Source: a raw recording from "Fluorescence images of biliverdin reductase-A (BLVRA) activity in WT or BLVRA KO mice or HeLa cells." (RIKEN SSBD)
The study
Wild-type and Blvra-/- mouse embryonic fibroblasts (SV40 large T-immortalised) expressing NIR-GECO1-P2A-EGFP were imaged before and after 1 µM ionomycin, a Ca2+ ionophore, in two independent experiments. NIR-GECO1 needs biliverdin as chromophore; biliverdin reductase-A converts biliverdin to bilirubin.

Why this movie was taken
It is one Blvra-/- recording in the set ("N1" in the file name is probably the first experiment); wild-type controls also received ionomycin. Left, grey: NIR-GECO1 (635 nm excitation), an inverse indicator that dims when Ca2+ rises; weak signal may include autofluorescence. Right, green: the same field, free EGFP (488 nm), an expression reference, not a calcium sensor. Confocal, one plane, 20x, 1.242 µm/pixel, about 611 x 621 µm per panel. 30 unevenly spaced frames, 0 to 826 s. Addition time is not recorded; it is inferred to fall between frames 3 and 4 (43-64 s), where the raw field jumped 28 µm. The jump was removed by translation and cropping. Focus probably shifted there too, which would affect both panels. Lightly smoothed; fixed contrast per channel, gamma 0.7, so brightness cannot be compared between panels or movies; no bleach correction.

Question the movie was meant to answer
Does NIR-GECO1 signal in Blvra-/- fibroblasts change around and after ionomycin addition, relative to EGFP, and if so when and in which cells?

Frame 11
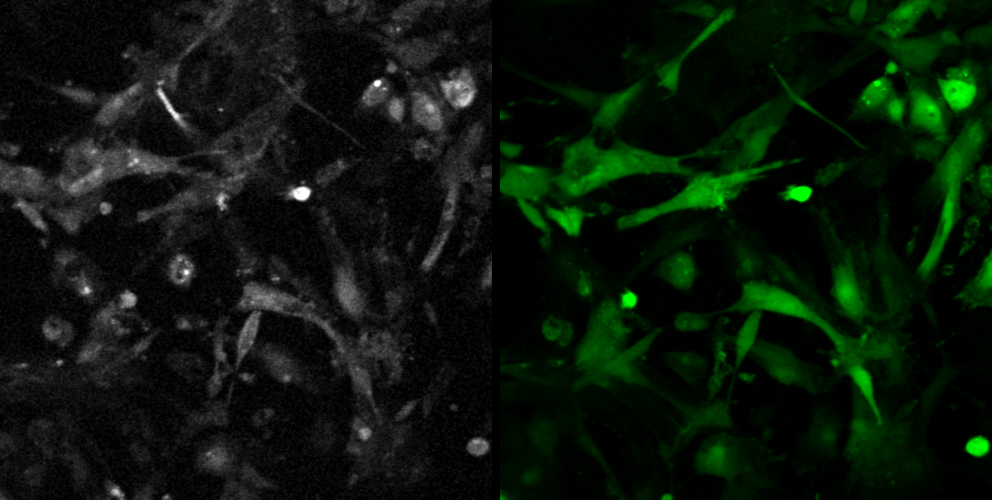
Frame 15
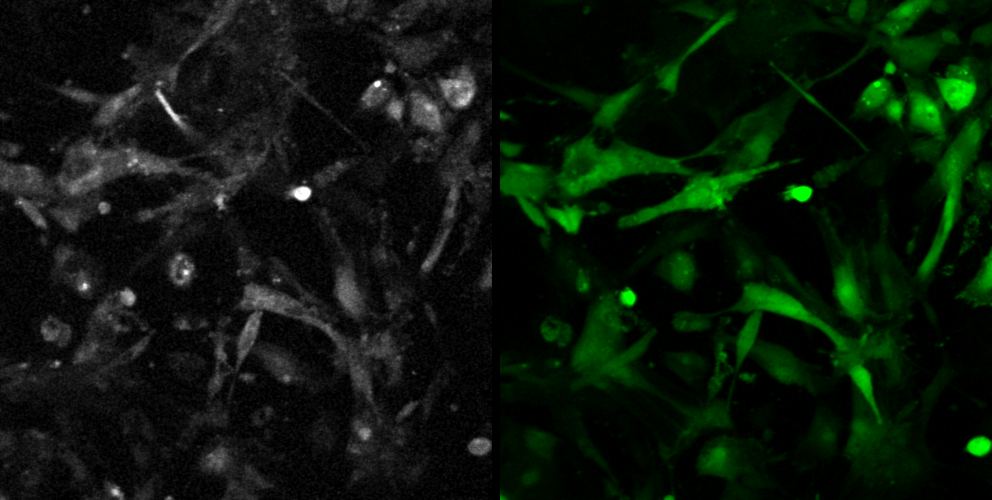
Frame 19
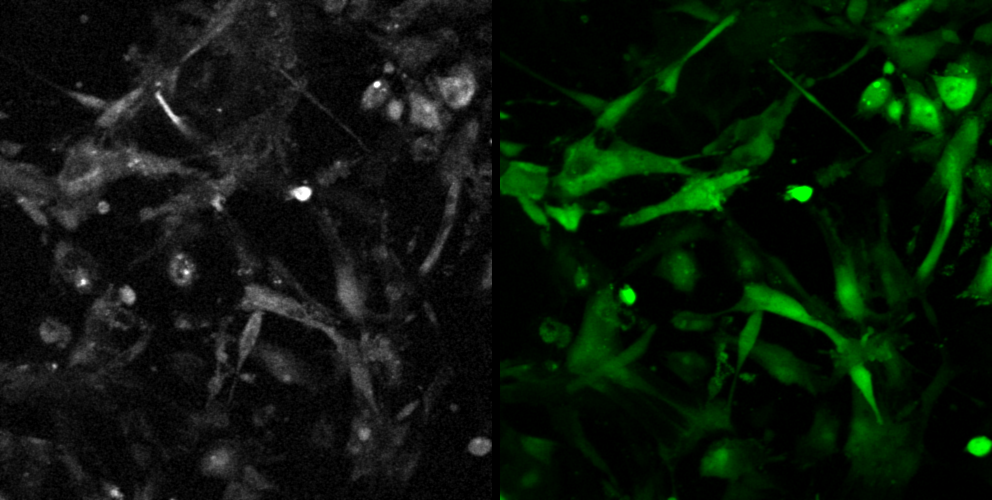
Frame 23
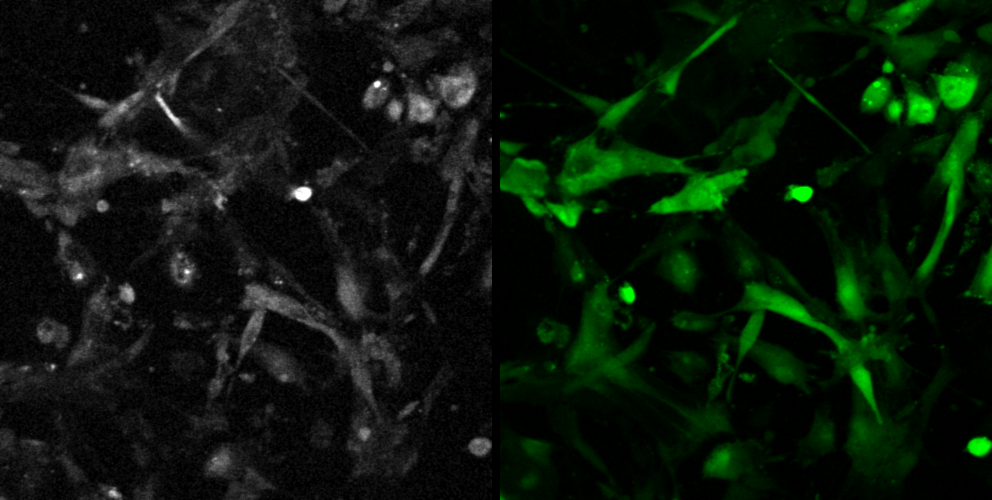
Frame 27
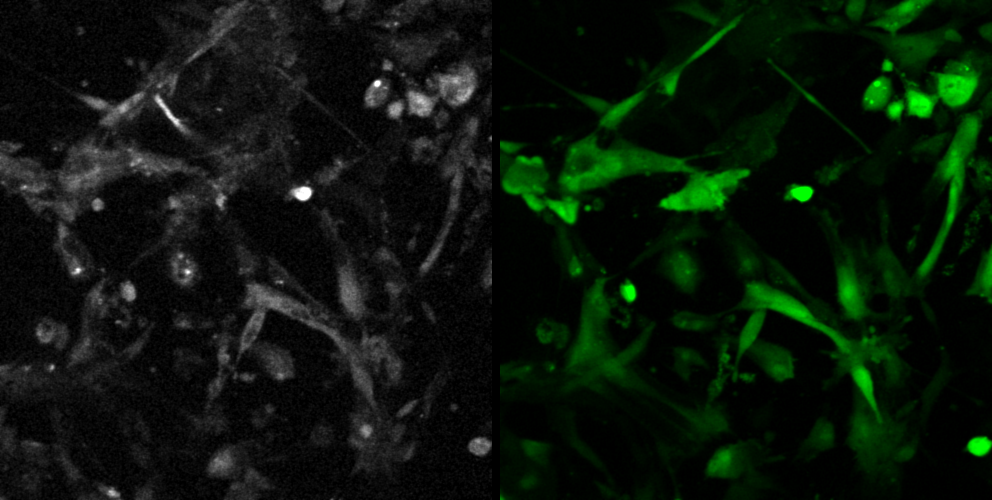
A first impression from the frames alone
A second, delayed NIR-GECO1 fall in two adjacent fibroblasts, followed by border collapse and lobes. In the frames and earlier notes, these two neighbours lose further NIR-GECO1 signal (456-513 s, then by 541 s) without matching EGFP loss. This comes minutes after the shared step near frame 7. Their borders then draw in, and EGFP-rich lobes form and remain at 826 s. A bath ionophore should load all cells on a similar schedule, so a late event confined to touching cells suggests a local failure of Ca2+ handling or passage from one cell to the next (inference). Ca2+ is known to activate myosin II and calpain, so the late rise may set the time of contraction. Thinning or rotation out of the plane is less likely while EGFP holds, but a single plane cannot exclude it.

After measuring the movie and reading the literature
Some fibroblasts take a second, late calcium-like step
Minutes after a calcium-raising drug had dimmed the calcium sensor across the field, 2 of 11 measured cells, which touch each other, dimmed abruptly a second time about 46 seconds apart and then pulled in; similar late dimming was found in selected cells of three of four other recordings, one of them wild type, but its cause is untested.

Missing tests first: there is no vehicle, Ca2+-free, second-indicator, gap-junction-blocker or z-stack recording, and I did not count every touching and non-touching cell in the other movies. Cause is therefore untested.

Ionomycin makes membranes permeable to Ca2+, so an inverse indicator should dim early and stay dim. Most measured cells here dim by about frame 7 and then change slowly. Two of 11 measured cells or cell groups do something more. The spread cell at the left edge falls from 117 to 80 units between 419 and 486 s; the small spindle touching it falls from 190 to about 100 between 454 and 549 s. EGFP changes little (225 to 217; 250 to 239). NIR/EGFP falls from 0.58 to 0.38 (SD 0.025) and from 0.81 to 0.37 (SD 0.026). NIR midpoints are 446+/-7 and 492+/-2 s; ratio midpoints are 432 and 498 s. The observation is real.

A second Ca2+ rise is the natural reading, but one uncalibrated indicator cannot prove it. Against it or limiting it: inner-box EGFP in the spread cell falls 9%; its NIR later creeps from 79 to 108, by recovery or by material entering the mask; and some cells elsewhere decline slowly with no step, as bleaching might give. Smoothing, gamma and cropping would not dim two cells alone; a single plane leaves some room for geometry.

The interpretation needs trimming. Late second falls occur in 3 of 4 other movies, including one wild type, with midpoints of 237, 360 and 392 s in the three cells fitted. These cells were selected by the scan, several other flagged clusters were gradual, and wild type 2 did not give a clear case. Some flagged cells are well apart, which favours cell-by-cell timing over passage, but contacts were not scored. One touching pair with a lag of one to two frames cannot establish transmission, and two other touching neighbours did not step.

On contraction: the small cell's area loss follows its fall (407 to 335 to 259 px), with slight shortening during it; in the spread cell the two coincide. Two other cells retract or lobe with no second step, so the step is not required.

The source paper compares cells before and 1 min after ionomycin; passages read give no later course. The nearest known result opened is delayed, cell-specific Ca2+ deregulation in SH-SY5Y cells, with stochastic timing also described in neurons. What remains new is only the occurrence of such a late NIR-GECO1 fall in some ionomycin-treated fibroblasts.

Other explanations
1) Passage from the spread to the small cell (gap junction, ATP): about 12%. For: contact, lag of 46-66 s; in Blvra-/- 1 two flagged clusters lie near one another, around 324 and 392 s. Against: two other touching neighbours did not step; other movies have flagged cells about 150-310 um apart (wild type 3 at 98,232 and 183,317, gradual; Blvra-/- 3 at 287,282 and 37,277, the latter gradual). Whether those cells touch other, dim cells was not scored.
2) Loss of NIR-GECO1 or its chromophore (proteolysis, bleaching): about 13%. Bleaching may explain the slow declines elsewhere but should not step. The spread cell's partial NIR rise (79 -> 108) speaks against permanent loss, if it is not a mask effect; the small cell shows no rise.
3) Thinning, rotation or focus: about 8%. Against: EGFP nearly level in the same pixels, steady neighbours. For: inner-box EGFP of the spread cell does fall 9% (244 -> 221), and both cells change shape near that time. The small cell's ratio fall after 549 s (0.41 -> 0.26) is mainly EGFP rising on contraction.
4) Leakage or lysis: about 2%; summed EGFP holds.
5) Contraction first, then Ca2+: about 5%. Possible for the spread cell (simultaneous); less so for the small cell.

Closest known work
Nearest: PMC3385639 (passages opened): SH-SY5Y cells with methadone fall into four Ca2+ response types, including early and delayed (15-20 min) deregulation in individual cells. Same kind of event; differs in cell type, trigger, delay and indicator; only drugs acting on mitochondria altered it.
PMC9313431 (passages opened): glutamate-treated neurons; delayed deregulation timing is stochastic per neuron and coincides with mitochondrial depolarisation. Not under ionophore.
PMC10511041 (passages opened): same cells and drug, before versus 1 min only.
PMC11548655 (passages opened): ionomycin (2.5 uM) in mouse fibroblasts activates RhoA in two phases (peak 4 min, second rise from about 8 min); no per-cell late Ca2+ step in the passages read.
PMC12338662 (passages opened): ionomycin in endothelial cells gives blebbing and largely synchronised dye entry at 20-30 min.
PMC4496347 (abstract only): gap-junction Ca2+ spread from a photodamaged cell.
Left as new: only that, under ionomycin, some fibroblasts show a second NIR-GECO1 fall minutes after the first, at differing times. Not a new mechanism.

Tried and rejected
Other candidates for the named cells: only the left-edge pair fits. Fall confined to touching cells: not supported as a rule, but contacts were not scored systematically. Second fall needed for shape change: rejected; the elongated cell at about (200,205) retracts its tips from frame 17 with NIR 111 -> 107 (frames 17-22), and the cell at about (285,375) shrinks and lobes from frame 25 with ratio 0.71-0.76. Front within the spread cell: none resolved; one edge strip could not be timed (error 1210 s), and the small cell's sub-strips were too uncertain (39-181 s). Knockout-specific: rejected by wild type 3. Blvra-/- 1 fixed-box area and EGFP are contaminated by the bright neighbour; the tracked trace was used. Blvra-/- 3 (287,282): area starts to shrink around the fall (1117 -> 1072 px, frames 11-13), so order is not resolved there.

Could processing have made it? Smoothing, gamma and cropping act equally on all cells, and the removed stage jump lies at frames 3-4, so they would not make a step at frames 18-20 in two cells only. The single plane and the left crop, which clips the spread cell, do limit it. Masks were hand-drawn moving polygons with an EGFP threshold, which can move with shape change. Cluster thresholds were mine; clusters are not independent cells.

